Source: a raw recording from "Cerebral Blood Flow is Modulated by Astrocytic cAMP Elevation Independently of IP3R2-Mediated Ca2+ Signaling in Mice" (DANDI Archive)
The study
Astrocytes wrap the brain's blood vessels. The authors ask whether raising astrocyte cAMP with bPAC, a blue-light-driven cAMP-making enzyme, changes vessel diameter, and whether this needs calcium release through IP3R2.

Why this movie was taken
It is one of many recordings, from the control group compared with bPAC mice, and may be uneventful. Male, 11 weeks, ketamine-xylazine anaesthesia; the file metadata lists an Itpr2 (IP3R2 gene) mutant strain, but the caption says only control. Somatosensory cortex from above, one-photon macroscope. Albumin-mScarlet labels plasma, so surface vessels are bright. Left: fluorescence. Right: smoothed change from the first 18 s, -5% (black) to +5% (white), mid-grey none. Bright lines along both walls mean widening, dark lines narrowing; one bright and one dark wall means movement. Blue light 18.9 to 21.9 s; its camera leak can dim all vessels. Clip 0 to 119.2 s, 150 frames, 0.8 s apart, each averaging 4 raw frames (part of a 1600-frame recording). Sideways shifts were corrected and broad brightness changes divided out, which limits what overall brightness can show. Scale not recorded; view may be rotated or mirrored.

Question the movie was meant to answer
Without bPAC, does vessel diameter change after the blue-light pulse, and if so when and where?

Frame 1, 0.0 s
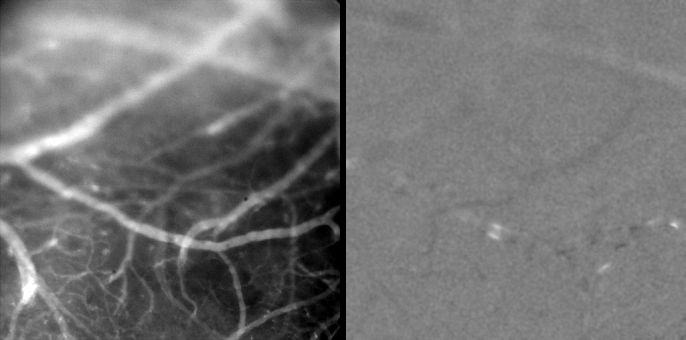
The brain's surface circulation is at rest here, before any blue light. Plasma albumin-mScarlet fills a branching network of pial vessels, from wide trunks to fine branches among the deeper, blurred ones. Nothing labels arteries separately from veins. In arterioles, smooth muscle tone sets the lumen: calcium-driven contraction narrows it and relaxation widens it, adjusting flow to local demand. From other work, astrocyte endfeet wrap brain vessels, but whether their calcium, largely released through IP3R2, controls this tone is disputed (PMC10487464).

In experimental mice, bPAC would turn blue light into astrocyte cAMP. This control lacks that step, so any response to the pulse at 18.9 s would have to come from light, heat or the vessels' own rhythm.

Against the average of the first 18 s, most vessels are near their mean. The long lower vessel is locally wider: on one arm, two short bright lines face each other across the lumen, where the vessel is about 7% wider than usual over little more than its own width in length. A patch of relaxed smooth muscle would do this, and it hints that the vessel is an arteriole. A slender vessel is faintly dark along its course, and a wide vessel near the edge is faintly bright.

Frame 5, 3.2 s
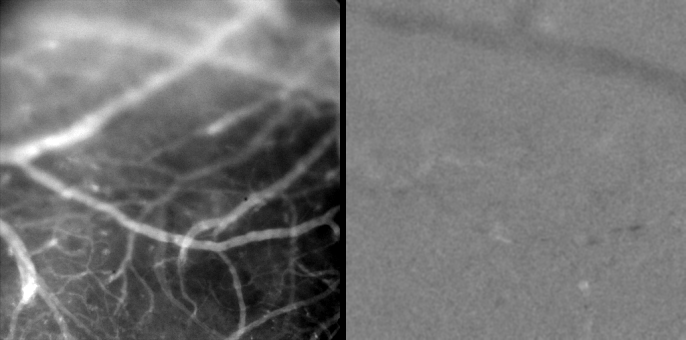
The resting circulation is fluctuating on its own, well before the light. The wide, out-of-focus vessel that crosses the main trunk stays near or slightly above its mean until 2.4 s, then drops below it along most of its visible length by 3.2 s. A drop within one frame is fast for smooth muscle, so a small change in depth, position or blood volume is a plausible cause. Its blurred walls cannot show whether it also narrowed, and one frame cannot show whether the change will last.

The matched pair on the long lower vessel fades over about 3 s as that segment returns toward its usual width. A patch of relaxed smooth muscle regaining tone fits this better than passing blood cells, because the patch stayed in place and both walls moved in together. On the vessel's far arm, a short dark line lies along one wall without a bright partner, so that stretch is probably slightly narrow.

The slender vessel that began slightly dark has returned to about its mean, which fits mild vasomotion but also small baseline drift.

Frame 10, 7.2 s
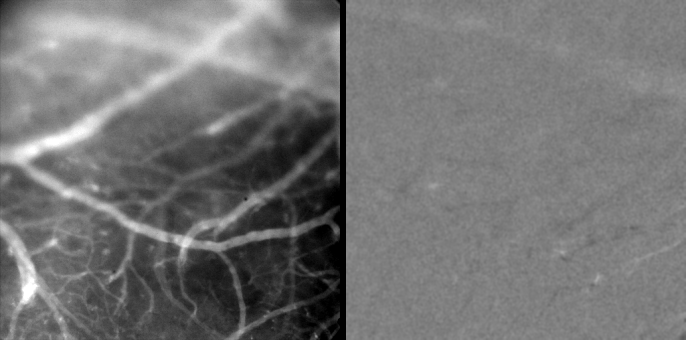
The wide, blurred vessel goes through a transient dip in plasma signal and recovers, so its resting state is rising and falling before any blue light. It is darkest at about 4.0 s, weaker by 4.8 to 5.6 s, near its mean at 6.4 s and slightly above it by 7.2 s. A swing lasting several seconds is slower than a single heartbeat or breath, although slow sampling could alias them. Slow vasomotion or shifting venous volume is also possible, and because its walls are blurred together, slight narrowing cannot be ruled out.

The far arm of the long lower vessel stays about 2 to 3% narrower than usual over a short stretch until about 6 s, with a thin dark line along one wall and no bright line opposite, then begins to recover. Meanwhile the same vessel slowly widens just beside its junction. Smooth muscle along this vessel therefore seems to change its tone in separate patches, some tighter and some looser at the same moment, although the changes are close to the smallest that can be resolved.

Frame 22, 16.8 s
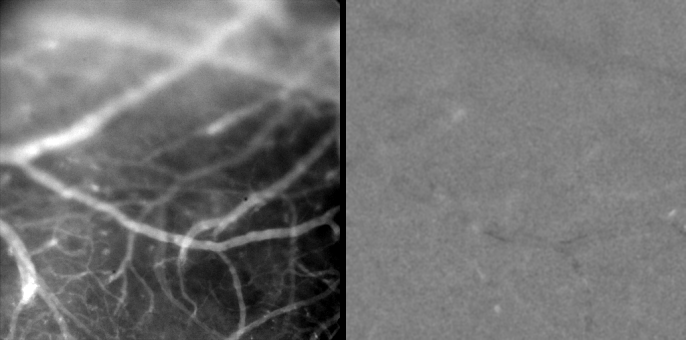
The circulation keeps fluctuating around its resting level, still before the blue light. The long lower vessel widens in two patches on the arm beyond its junction at about 9.6 to 14 s, by roughly 3 to 5% of its width. Nearer the junction both walls move out; farther along only one does, but the other does not follow it, so the lumen still gains width. By 16 to 16.8 s the vessel is instead slightly narrower than average and a thin dark line runs through the junction. Smooth muscle relaxing and tightening in patches explains this better than plasma streams, and any response to light must stand out from this spontaneous vasomotion.

The wide, blurred vessel turns faintly darker around 8.8 to 10.4 s, clearly brighter at 12.0 and 13.6 s, near its mean at 15.2 s and faintly dark again by 16.8 s. With the earlier dip, this suggests a loose rhythm of roughly 6 to 7 s. The cycles are few and uneven, and undersampled breathing could still produce them. A slender, bent segment beside the upper end of a lower branch also brightens faintly at 12.8 to 13.6 s.

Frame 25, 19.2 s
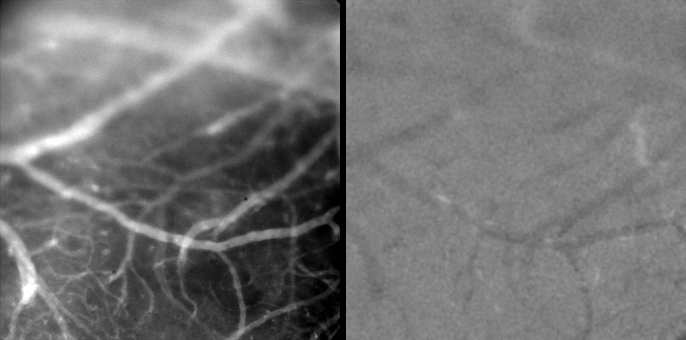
The blue light has just come on, and the vessels show no convincing response yet. At 19.2 s the long lower vessel, its branches and part of the main trunk all darken together, within one frame and across their full width, without paired dark lines along the walls. Smooth muscle would be unlikely to constrict so many vessels at once this quickly. Blue light leaking into the camera explains this better, because added background lowers the vessels' fractional contrast. The pulse also arrives when the long lower vessel is in a slightly narrow phase, about 0.5% below its mean, so some rebound would be expected without any light effect. A short bright spot on its wall toward the main trunk is already forming at 17.6 to 18.4 s, before the light.

The wide, blurred vessel is slightly above its mean at 18.4 s, roughly 5 s after its last bright phase, as its loose resting rhythm would predict. The slender, bent segment brightens again, faintly at 18.4 s and more strongly at 19.2 s. It did the same at about 13 s, so this is not a light response. It may be carrying more plasma and fewer red cells, or widening slightly; its walls are not resolved.

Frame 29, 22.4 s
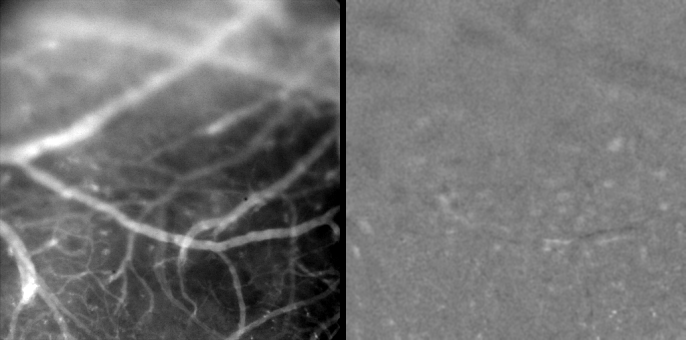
The long lower vessel widens locally during the blue pulse. Between its junction and the crossing vessel, two short bright lines appear on opposite walls by 20.8 s and are still there at 22.4 s: that stretch is about 6% wider, with both walls moving out equally. Two more stretches toward the main trunk widen by about 4 to 5%, each mainly on one wall, the first having begun just before the light. This is the size of the patches seen before the pulse, so it could be spontaneous vasomotion. In other work, though, blue light alone relaxes arteriolar smooth muscle in naive mice (PMC5290324), so a small light effect is possible. On the far arm, a dark line beside a bright one shows a slight sideways shift instead.

The shared dimming lasts through 20.8 s, weakens at 21.6 s and is nearly gone by 22.4 s, tracking the light as camera leak would. Small round spots between the surface vessels brighten from about 20.0 s and are strongest at 22.4 s, after light-off, so leak alone does not explain them. Many lie on small structures that were already bright, perhaps penetrating vessels or capillaries filling or widening; a small focus shift could also do this.

The wide, blurred vessel dips at 20.0 to 20.8 s, partly through leak. The slender segment fades by 20.0 s.

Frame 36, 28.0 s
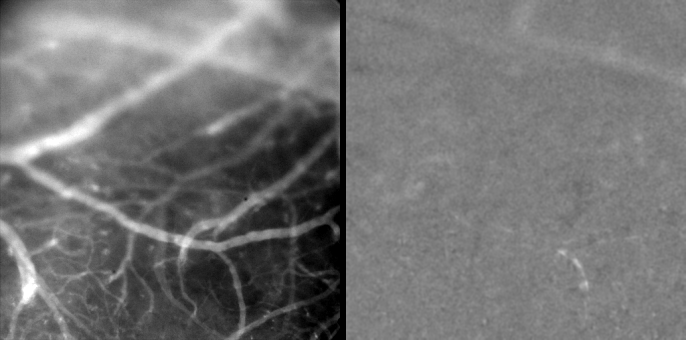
The local widening of the long lower vessel dies away where it began and appears at new places. The matched pair beside the crossing vessel fades by about 25 s, a patch right at the junction widens by about 5% from 25.6 s, and the descending branch follows at 27.2 to 28.0 s with a bright streak along one wall. That wall moves outward while the opposite one moves in only slightly, so the branch gains about 4% in width and has not merely shifted. Averaged along its length, the long vessel stays about 0.6% above its mean after light-off, against about 0.2% below it in the 8 s before the pulse. That rise is small and started from a narrow phase, so spontaneous vasomotion and a weak light effect both fit. The trunk and the crossing vessel show no comparable local widening.

The round spots fade gradually from 22.4 s to about half their peak by 28.0 s. Brief filling or widening of penetrating vessels, or a focus shift that slowly reverses, would look the same. The far arm's bright and dark lines fade by about 25 s as it settles back.

The wide, blurred vessel is mostly dark until 27.2 s, then turns bright within one frame, with a fainter dark side. This looks more like movement or a focus shift than relaxation, and about 9 s since its last bright phase weakens the suggested 6 to 7 s rhythm.

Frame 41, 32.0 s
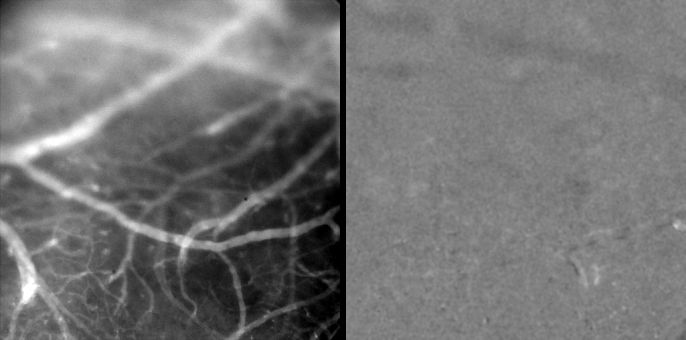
The descending branch is the vessel that changes most, and briefly. It stays about 4% wider until 30.4 s, narrows again by 32.0 s, and at that point shows a dark line beside a bright one: one wall has come back in while the other is still displaced, so the branch has ended slightly shifted. The bright streak that marked the widening weakens over the same 2 s. Smooth muscle relaxing and then regaining tone over about 5 s fits this, with a small sideways movement on top. Short bright lines beside the branch lie just outside it and probably belong to a fine neighbour. A bright spot also appears at the far end of the long lower vessel at 32.0 s. No large vessel holds a new width about 10 s after light-off, and the long lower vessel's slight average widening is back near its mean by about 31 s.

The wide, blurred vessel has a bright side against a dark one at 28.8 s, is mainly dark at 29.6 s and is only faintly dark afterwards. This strengthens the case for movement, perhaps from breathing or pressure changes. Such swings were present before the light, so they are not a light response.

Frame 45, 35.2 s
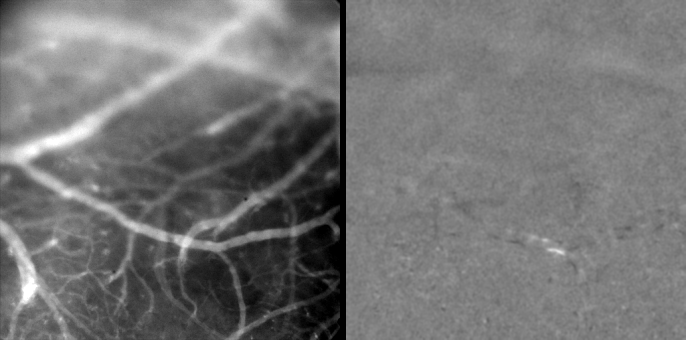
The long lower vessel widens again beside its junction, about 13 s after light-off. A short bright streak appears along its lower wall at 32.8 s and strengthens through 34.4 s, and a second streak, faint from 33.6 s, runs near the opposite wall slightly farther along and is clearer by 35.2 s. The stretch becomes up to about 5 to 6% wider. Each wall moves out where it brightens while the wall facing it stays nearly still, so the lumen gains width and the vessel has not just moved. Smooth muscle relaxing unevenly around the circumference would do this; a shifting plasma-rich layer at the wall is less likely because the streaks stay in place for seconds. The same site widened before the light, at about 8 s, which argues against a specific response. The large vessels otherwise keep their resting width.

The descending branch keeps its dark line while the first streak builds. The bright spot at the vessel's far end fades. The wide, blurred vessel goes from faintly dark to bright along one side and dark along the other, again suggesting movement.

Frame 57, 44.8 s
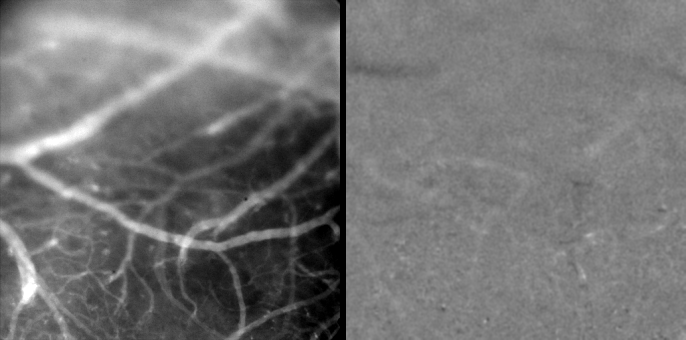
The long lower vessel keeps changing width one patch at a time, about 23 s after light-off, and no large vessel holds a new width. The two staggered streaks beside the junction persist through 36.8 s, weaken at 38.4 s and are gone by 41.6 s as that stretch returns to its resting width. From 41.6 s a new patch widens by about 4 to 5% on the arm beyond the junction, with both walls moving out, and it is still wide at 44.8 s. A patch of relaxed smooth muscle regaining tone while another lets go explains this sequence. By 44.8 s a bright line beside a dark one reappears in the descending branch, which fits a slight shift.

At 44.8 s, two connected slender, blurred vessels above the junction brighten faintly along their courses. They may be holding more plasma or widening slightly, but their walls are unresolved and one frame cannot separate this from a focus shift.

The wide, blurred vessel is near its mean for much of the interval, then darkens along one edge at 44.8 s. A nearby dark band has strengthened since 38.4 s, probably a slow depth or blood-volume change.

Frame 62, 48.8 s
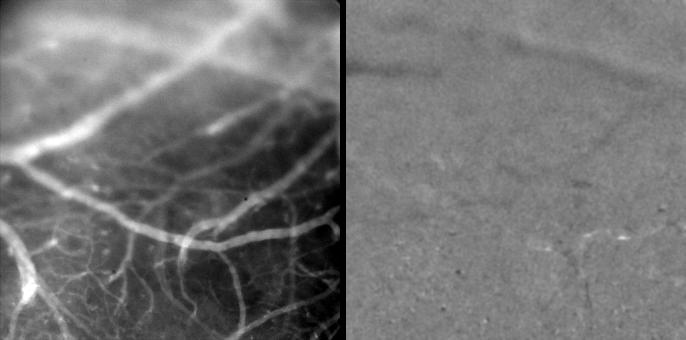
The large surface vessels still hold their resting width about 27 s after light-off, while the long lower vessel hands its local widening outward along one arm. The patch nearest the junction weakens by about 48 s, just as one farther out begins to widen at 48.0 to 48.8 s, mainly along one wall, and a smaller patch brightens on the other side of the junction. These are separate places coming and going, so local changes in smooth muscle tone fit better than a signal spreading along the vessel. The descending branch narrows slightly, its bright line replaced by a thin dark one from 45.6 s.

The deeper vessels continue their brief swings. The two slender vessels that brightened at 44.8 s have mostly lost that brightening by 46.4 s, which rules out sustained widening. At 48.8 s parts of them turn faintly dark, just as the wide, blurred vessel goes from bright along one side at 48.0 s to a broad dark band. Reversal within one frame, shared by out-of-focus neighbours, suggests a small depth shift or blood-volume change more than smooth-muscle constriction. The dark band near the wide vessel persists, so it probably reflects slower drift.

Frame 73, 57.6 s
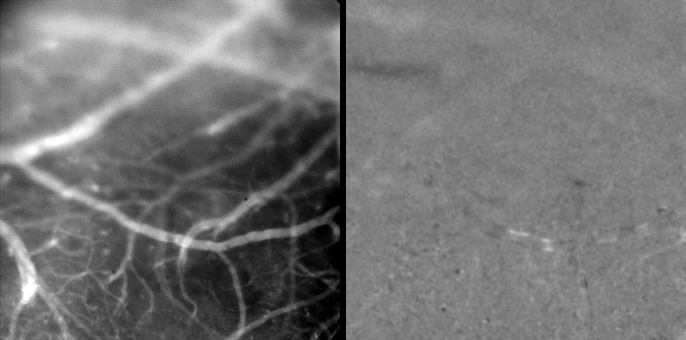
The long lower vessel is widening strongly but briefly in short segments, while the large vessels show no sustained change about 36 s after light-off. On the arm beyond the junction, short bright lines mark both walls farther along at 52.0 to 52.8 s, where the vessel is about 6% wider, then weaken by 56.0 s. On the other side of the junction, a bright spot at 54.4 s becomes a short matched pair by 56.0 s, with a streak along the upper wall beside it, and these remain at 57.6 s as that stretch approaches its own 6 to 7% widening.

Walls that move apart together cannot be explained by the vessel shifting, and plasma streaming would not readily brighten both. Local vasomotion, with smooth muscle relaxing in patches, is the likeliest cause and again marks this vessel as a probable arteriole. Comparable paired and one-sided patches occurred before the pulse, which argues against a light response.

The wide, blurred vessel swings from dark at 52.0 to 52.8 s to faintly bright in places at 56.0 s, much as before the light.

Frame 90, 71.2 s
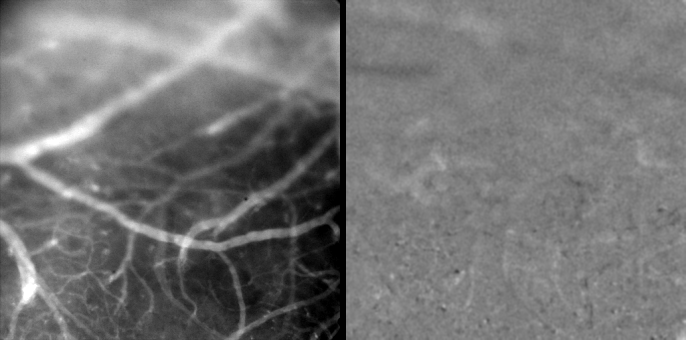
The widening beside the junction shifts along the long lower vessel before it dies away, leaving the large vessels at their resting width about 49 s after light-off. The matched pair gives way to a mainly single streak by 60.0 s. The neighbouring stretch, right at the junction, then widens by about 7% by 62.4 to 64.0 s, when a spot also appears down the descending branch, and nearly everything is gone by 68.8 s. The peak moves less than two vessel widths in about 6 s, far slower than plasma travels in pial vessels, so relaxation may have spread from one group of smooth muscle cells to the next. Two neighbouring patches relaxing in turn would look the same.

By 71.2 s, slender branches below this vessel and diffuse patches above it are faintly bright, perhaps from extra plasma or a small depth shift. The wide, blurred vessel keeps swinging both ways, with its brightest phase of this interval at about 65.6 s, as it did before the light.

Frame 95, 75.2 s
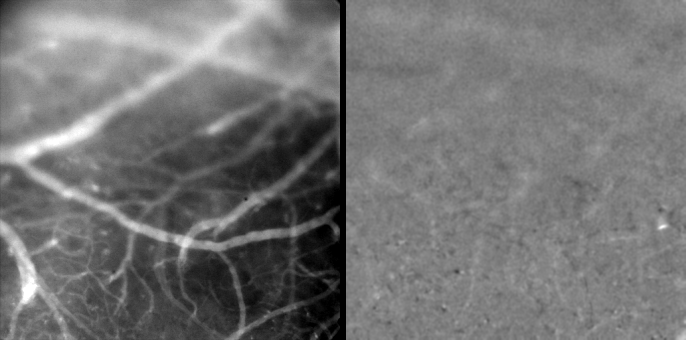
The far end of the long lower vessel widens abruptly, while the large surface vessels still show no sustained widening or narrowing about 53 s after light-off. A compact spot on the lower wall appears within one frame at 74.4 s and persists at 75.2 s. There the lower wall bulges outward and the upper wall does not move, so the lumen is about 7% wider over roughly one vessel width. Smooth muscle relaxing on one side of the vessel could do this; a small side branch filling at the wall is an alternative. It is a single patch, and streaks along the same arm flicker on one wall only, giving no support to a travelling wave.

The slender, bent segment that brightened at about 13 and 19 s does so again, faintly at 71.2 s, most strongly at 72.0 to 72.8 s, and it is nearly gone by 73.6 s. Its repeated brief brightening suggests intermittent plasma-rich filling of a small deeper vessel; its walls are unresolved.

The wide, blurred vessel brightens faintly around 73.6 s, and the neighbouring dark band weakens, consistent with reversible drift.

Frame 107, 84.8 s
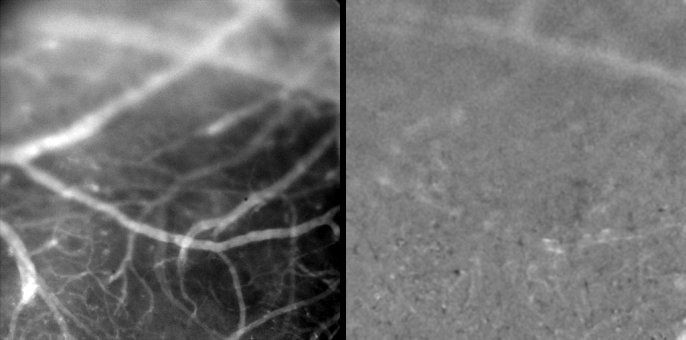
The long lower vessel goes on widening in brief, separate patches, and no large surface vessel has held a new width by about 63 s after light-off. The far-end patch fades by about 79 to 80 s, while a neighbour nearer the junction is about 4% wider at 76.8 to 78.4 s. A patch at the junction itself begins by 81.6 s and becomes two short lines near opposite walls by 83.2 to 84.8 s, with a fainter line along the arm's lower wall.

The long middle of the arm is skipped between the far patches and the junction, and the junction patch then extends away from the junction, opposite to the shift at 58 to 64 s. Relaxation therefore does not travel in one fixed direction; particular sites seem to let go in turn. Their resemblance to earlier episodes fits spontaneous activity rather than a delayed light response.

The wide, blurred vessel brightens through 78.4 s, returns near its mean by 80.0 to 83.2 s, then brightens strongly again at 84.8 s. The brightening lies mainly along one side and extends into a short blurred side branch, which fits a shared depth or blood-volume shift better than tone in one vessel.

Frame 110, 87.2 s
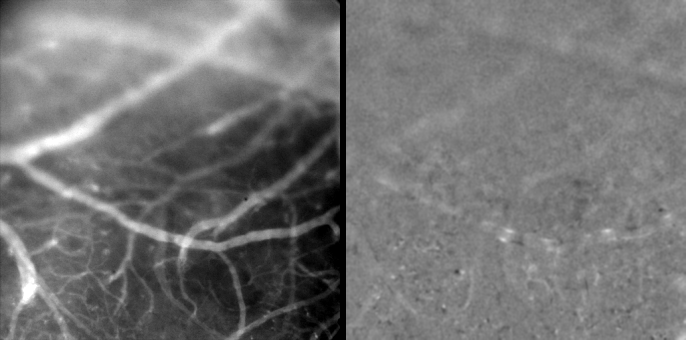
The long lower vessel now widens at several separate places at once, while the other large vessels keep their resting width about 65 s after light-off. The short lines beside the junction persist. A new spot just past the crossing vessel emerges at 85.6 s and strengthens through 87.2 s into short lines near both walls, about 5% wider with both walls moving out, and further patches widen along the arm beyond the junction. About a sixth of the vessel's length is clearly widened, and its average width rises about 0.9% above its mean, matching or slightly exceeding the rise around the pulse. Patches of smooth muscle relaxing together, perhaps under a shared drive such as nerve input or pressure, would explain this. Because it happens spontaneously more than a minute after the light, the similar rise at the pulse need not have been caused by it.

The wide, blurred vessel stays bright along one side through 86.4 s, then falls back near its mean by 87.2 s as a slender, deeper vessel above the junction faintly brightens. Such a quick exchange fits a depth or blood-volume shift better than a change in tone.

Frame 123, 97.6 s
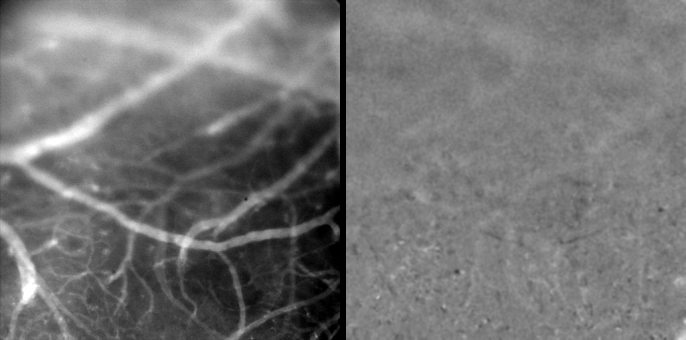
The long lower vessel loses its scattered widening and becomes slightly narrower than average near the junction, while the large vessels otherwise hold their resting width about 76 s after light-off. Its bright patches weaken at 88.8 s; by 90.4 s mainly the one near the crossing vessel remains, faintly, with a spot at the junction at 92.8 s and little by 94.4 s. By 96.0 to 97.6 s a thin dark line lies along part of the arm on each side of the junction, and the stretch between junction and crossing vessel is about 1 to 2% below its usual width. Smooth muscle regaining tone after a bout of relaxation fits this order, supporting spontaneous vasomotion. The narrowing is near the limit of what can be resolved, so a slight shift may contribute to the dark lines.

The wide, blurred vessel darkens at 88.8 s just as the slender, deeper vessel above the junction brightens along its course. Both are nearer their means at 90.4 s, and the wide vessel is faintly bright at 92.8 s. This brief opposite swing again suggests a depth or blood-volume shift, not a delayed light response.

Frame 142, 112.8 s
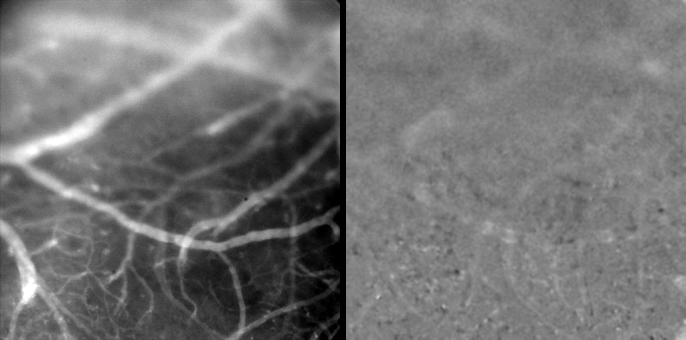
The long lower vessel goes through another cycle of relaxation, tightening and relaxation, while no large vessel holds a new width about 91 s after light-off. The narrow phase of 97.6 s gives way to a spot beside the junction and a thin streak on the arm beyond at 100.0 s, then staggered short lines reaching toward the crossing vessel at 102.4 s, where local widening reaches about 6%. By 108.0 s dark lines return on both arms and along the descending branch. From 109.6 to 112.8 s a matched pair of short lines marks a stretch just past the crossing vessel, where both walls have moved out by similar amounts and the vessel is about 3% wider. Smooth muscle relaxing and regaining tone explains this alternation, roughly every 10 to 15 s since 84 s, and this stretch also widened at 87 s, so the same sites are being used again.

The wide, blurred vessel brightens at 100.0 to 102.4 s, returns near its mean, then brightens again by 108.0 to 110.4 s. A diffuse patch over the main trunk's thick segment strengthens by 112.8 s, perhaps from local filling or a focus shift.

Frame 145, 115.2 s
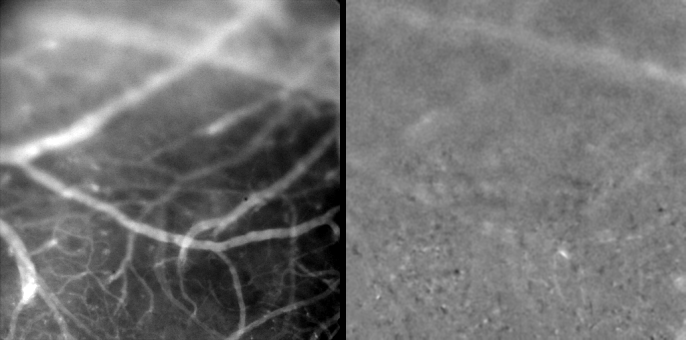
The large surface vessels still hold no new width about 93 s after light-off, while the wide, blurred vessel enters another bright phase. Its plasma signal builds from faint at 113.6 s to clear by 114.4 to 115.2 s along most of its visible length. Its walls are unresolved, so increased blood volume, slight widening or a depth shift could all produce this. Similar swings before the pulse argue against a light response.

The deeper, slender vessel above the junction brightens faintly along its course by 114.4 s and fades by 115.2 s, when the sharper crossing vessel is faintly bright instead. These brief changes probably reflect small shifts in plasma content or depth.

On the long lower vessel, the patches near the crossing vessel weaken, and the junction widens once more: a compact spot at the origin of the descending branch appears at 113.6 s and strengthens as the vessel there becomes about 6% wider. Local relaxation is the likeliest cause, because this site has widened repeatedly. The patch over the main trunk shrinks somewhat but remains.

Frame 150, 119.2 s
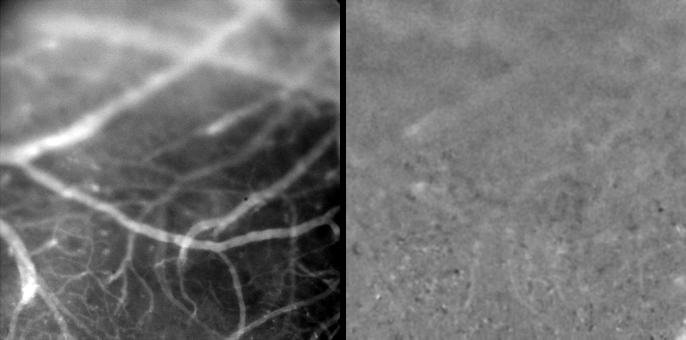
The surface circulation ends the clip, about 97 s after light-off, with no sustained dilation or constriction following the pulse. Without bPAC, the long lower vessel widened slightly and briefly around the light, but no more than it did later on its own, so this single pulse shows no clear light effect on diameter. Unresolved walls and corrected brightness could hide small changes in other vessels.

Resting fluctuations continue. The wide, blurred vessel stays bright through 116.0 s, dims by 116.8 s and is near its mean by 119.2 s. As it fades, the deeper, slender vessel above the junction brightens faintly along its course at 118.4 s and partly persists. This exchange again suggests shifting depth or blood volume. The spot at the descending branch's origin weakens and is nearly gone by 118.4 s as the junction regains its tone, while two slender lower branches brighten faintly, perhaps holding slightly more plasma.

The patch on the main trunk strengthens at 116.0 s and lasts to the end, with a faint extension along the trunk. Without paired wall lines, slight movement or a focus change is likelier than relaxing smooth muscle.

